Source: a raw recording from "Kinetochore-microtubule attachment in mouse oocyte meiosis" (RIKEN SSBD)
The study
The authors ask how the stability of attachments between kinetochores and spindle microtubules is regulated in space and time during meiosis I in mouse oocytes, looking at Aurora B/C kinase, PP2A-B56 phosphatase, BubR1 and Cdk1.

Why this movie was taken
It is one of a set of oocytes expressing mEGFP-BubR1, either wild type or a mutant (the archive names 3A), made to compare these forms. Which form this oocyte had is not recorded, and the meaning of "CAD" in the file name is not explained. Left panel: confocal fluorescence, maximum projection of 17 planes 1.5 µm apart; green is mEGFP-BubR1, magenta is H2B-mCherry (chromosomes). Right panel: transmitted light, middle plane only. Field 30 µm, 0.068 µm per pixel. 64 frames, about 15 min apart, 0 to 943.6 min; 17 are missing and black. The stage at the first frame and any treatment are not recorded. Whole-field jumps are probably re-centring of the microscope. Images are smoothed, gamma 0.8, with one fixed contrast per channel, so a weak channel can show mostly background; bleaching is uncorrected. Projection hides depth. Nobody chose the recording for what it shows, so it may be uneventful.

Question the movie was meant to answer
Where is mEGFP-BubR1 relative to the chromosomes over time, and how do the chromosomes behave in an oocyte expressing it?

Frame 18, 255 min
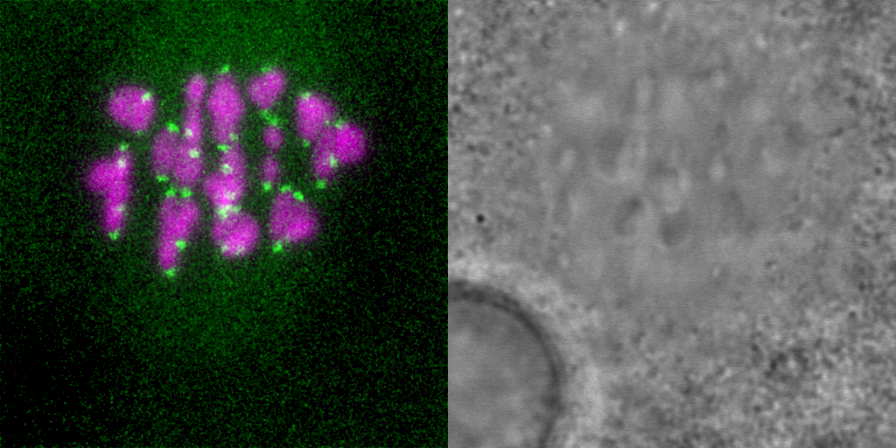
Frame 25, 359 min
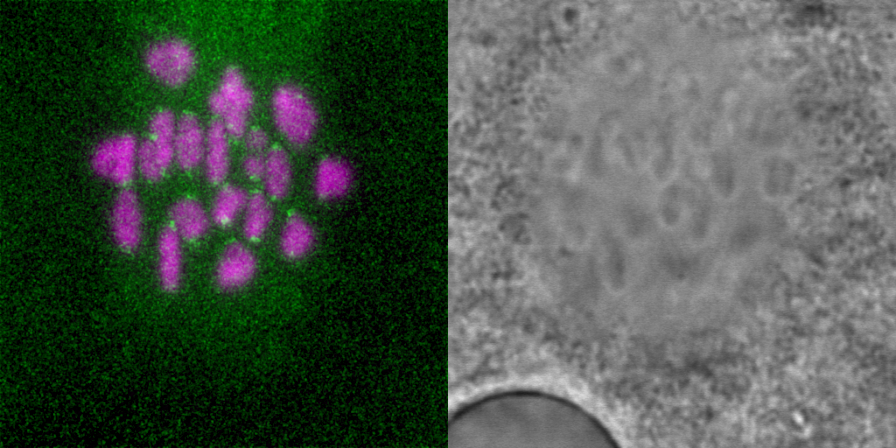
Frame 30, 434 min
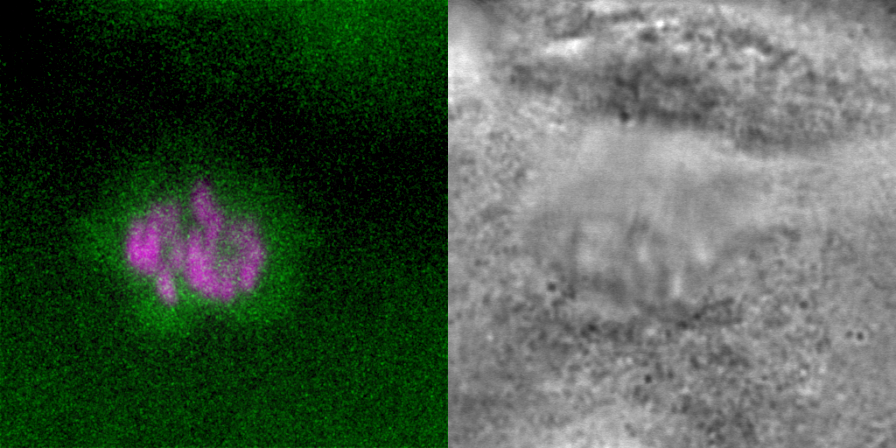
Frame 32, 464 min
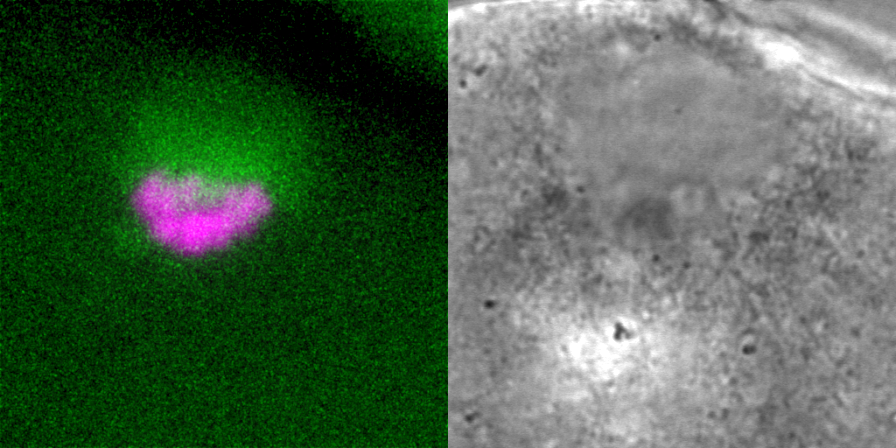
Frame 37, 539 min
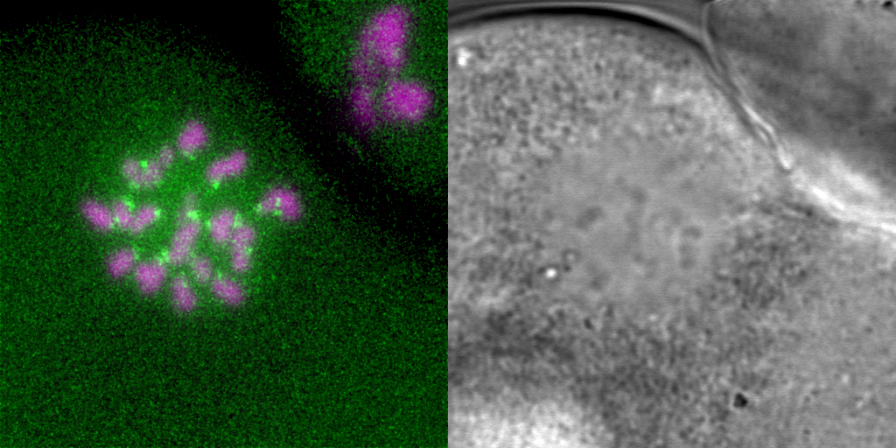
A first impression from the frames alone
Anaphase I starts from a dispersed bivalent array, with no tight plate and only residual kinetochore BubR1. Seen: at 404 min bivalents still covered about 15 µm along the spindle axis, with roughly a quarter of peak mEGFP-BubR1 left at kinetochores. At 419 min two coherent groups lay about 15 µm apart. Known: the mouse oocyte checkpoint tolerates a few misaligned chromosomes, but here most of the set looks loosely aligned. Inference: attachments may stabilise and satisfy the checkpoint away from the equator, as excess or mutant BubR1-PP2A-B56 could promote. Tilt in depth may exaggerate the spread, so confidence is moderate.

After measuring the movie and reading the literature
Chromosomes looked scattered just before the first division
In one mouse egg cell, the last image before its chromosomes separated showed them spread out rather than in a thin line, but the flattened image may have been seen at an angle, so it cannot show that division began without proper alignment.

At the end of meiosis I the bivalents of a mouse oocyte gather near the spindle equator and homologues then separate. The first reader saw this oocyte enter anaphase from a loose-looking array and suggested that attachments had stabilised away from the equator. The claim rests on one anaphase in one oocyte, and the test it needs, each bivalent's depth, cannot be run on a maximum projection.

The projected picture is real. At 404 min 19 bivalents are as spread along the spindle axis as across it (SD 3.57 and 3.56 µm), with 8 of 19 within 2 µm of the median. The quoted 15 µm is the outer span including bivalent length. In the next frame two groups lie about 15 µm apart. At most about a third of peak kinetochore BubR1 remains, as early foci are saturated.

The projection could have produced this look. As a stand-in for depth I measured how bivalent contrast in the single transmitted plane changes along the axis. It changes in the same direction in 11 of 11 frames, 6 significantly, and not across the axis. In L10 this gradient is absent in 4 of 4 narrow frames and present in 5 of 8 later frames, with no anaphase. The separated groups, normally thin discs, are also broad. These favour an oblique view.

Several results go the other way. In frame 28 itself the gradient is not significant (rho -0.17, p 0.46). A flat circular disc cannot give equal spreads unless seen pole-on, so the array must be 15-30% longer in the hidden direction or some axial scatter is real. The axial spread exceeds the narrowest in L10 and L19, and the in-plane axis hardly turns. L19, the only other testable division, also widens before anaphase, but shows no gradient in 0 of 6 frames.

The mechanism is untested: attachment, Mad2 and PP2A-B56 were not imaged, the BubR1 form is unrecorded and there is no uninjected oocyte.

Modest looseness would not be new. The nearest paper opened, PMC5665484, states that several misaligned bivalents do not alter meiosis I timing. What would be new is anaphase with most of the set unaligned, which this movie does not show. The source paper's text and captions could not be read.

I judge an oblique view of an ordinary, perhaps slightly loose or oval array about 60% likely, real looseness about 28%, late movement about 7% and a BubR1 effect about 5%. Interest is low.

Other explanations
1. Real axial dispersion at anaphase onset in an otherwise ordinary oocyte (about 28%; 1 of 1 anaphases compatible). For: frame 28 lacks a significant focus gradient; disc geometry leaves a residue; axial SD exceeds narrow views in the other movies; L19 frame 25 also widens without a gradient; one trailing dyad. Against: focus gradient in 6 of 11 earlier frames; separated groups also broad. Needs the z-stack.

2. Dispersion caused by excess or mutant BubR1-PP2A-B56 stabilising attachments away from the equator (about 5%). For: fits the study's pathway. Against: L10, with strong persistent kinetochore BubR1, forms a narrower array and does not divide in the frames seen, though its construct is unknown. Untested: genotype, cold-stable microtubules, Mad2, PP2A-B56, uninjected control.

3. Late congression or rotation between 404 and 419 min (about 7%). For: 15 min sampling, re-centring between frames 28 and 29. Against: no intermediate frame, so untestable.

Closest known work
Nearest: PMC5665484 (passages opened), which states that several misaligned bivalents do not change meiosis I timing in mouse oocytes, citing Lane 2012. Same: anaphase need not await full alignment. Left as new, if real: most of the set rather than several bivalents; this movie does not show that. The primary papers (Lane 2012, Gui and Homer 2012, Sebestova 2012) were not opened.

PMC3898714 (passages opened): the meiosis I checkpoint responds weakly to a few achiasmate or misaligned chromosomes; with cleaved cohesin or checkpoint override, chromosomes segregate without congressing. Differs: genetic or forced conditions.

PMC3816256 (passages opened): low-amplitude oscillation of bi-oriented chromosomes around the plate in normal oocytes; disturbed congression without Sgol2.

PMC7072534 (passages of review opened): summarises Yoshida 2015 and doubts that kinetochore BubR1 is needed.

PMC3220673 (passages opened): one bivalent can hold the checkpoint, the opposite emphasis.

PMC7363986 (passages opened): attachment errors in vitrified oocytes.

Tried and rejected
Watershed counts (21-28 objects) over-split bivalents, so hand centroids were used for frames 28 and 29; these carry judgement error. Projected texture length as a tilt gauge was uninformative: it does not track the ratio in L10 either (rho 0.07). It did fall with time in main (rho -0.67, p 0.02), which could be tilt or thickening. H2B brightness against y gave no consistent depth cue. Solving for tilt with a circular disc failed because SDy equals SDx (the 89.5 degree answers in a check are not physical). Stack clipping of the upper group in frame 29: near-equal intensity argues against much loss. The rotated-mask null of a check scatters from -0.29 to 0.43 in main, so single-frame gradients are weak evidence. Scale used 0.067 µm per pixel (record 0.068).

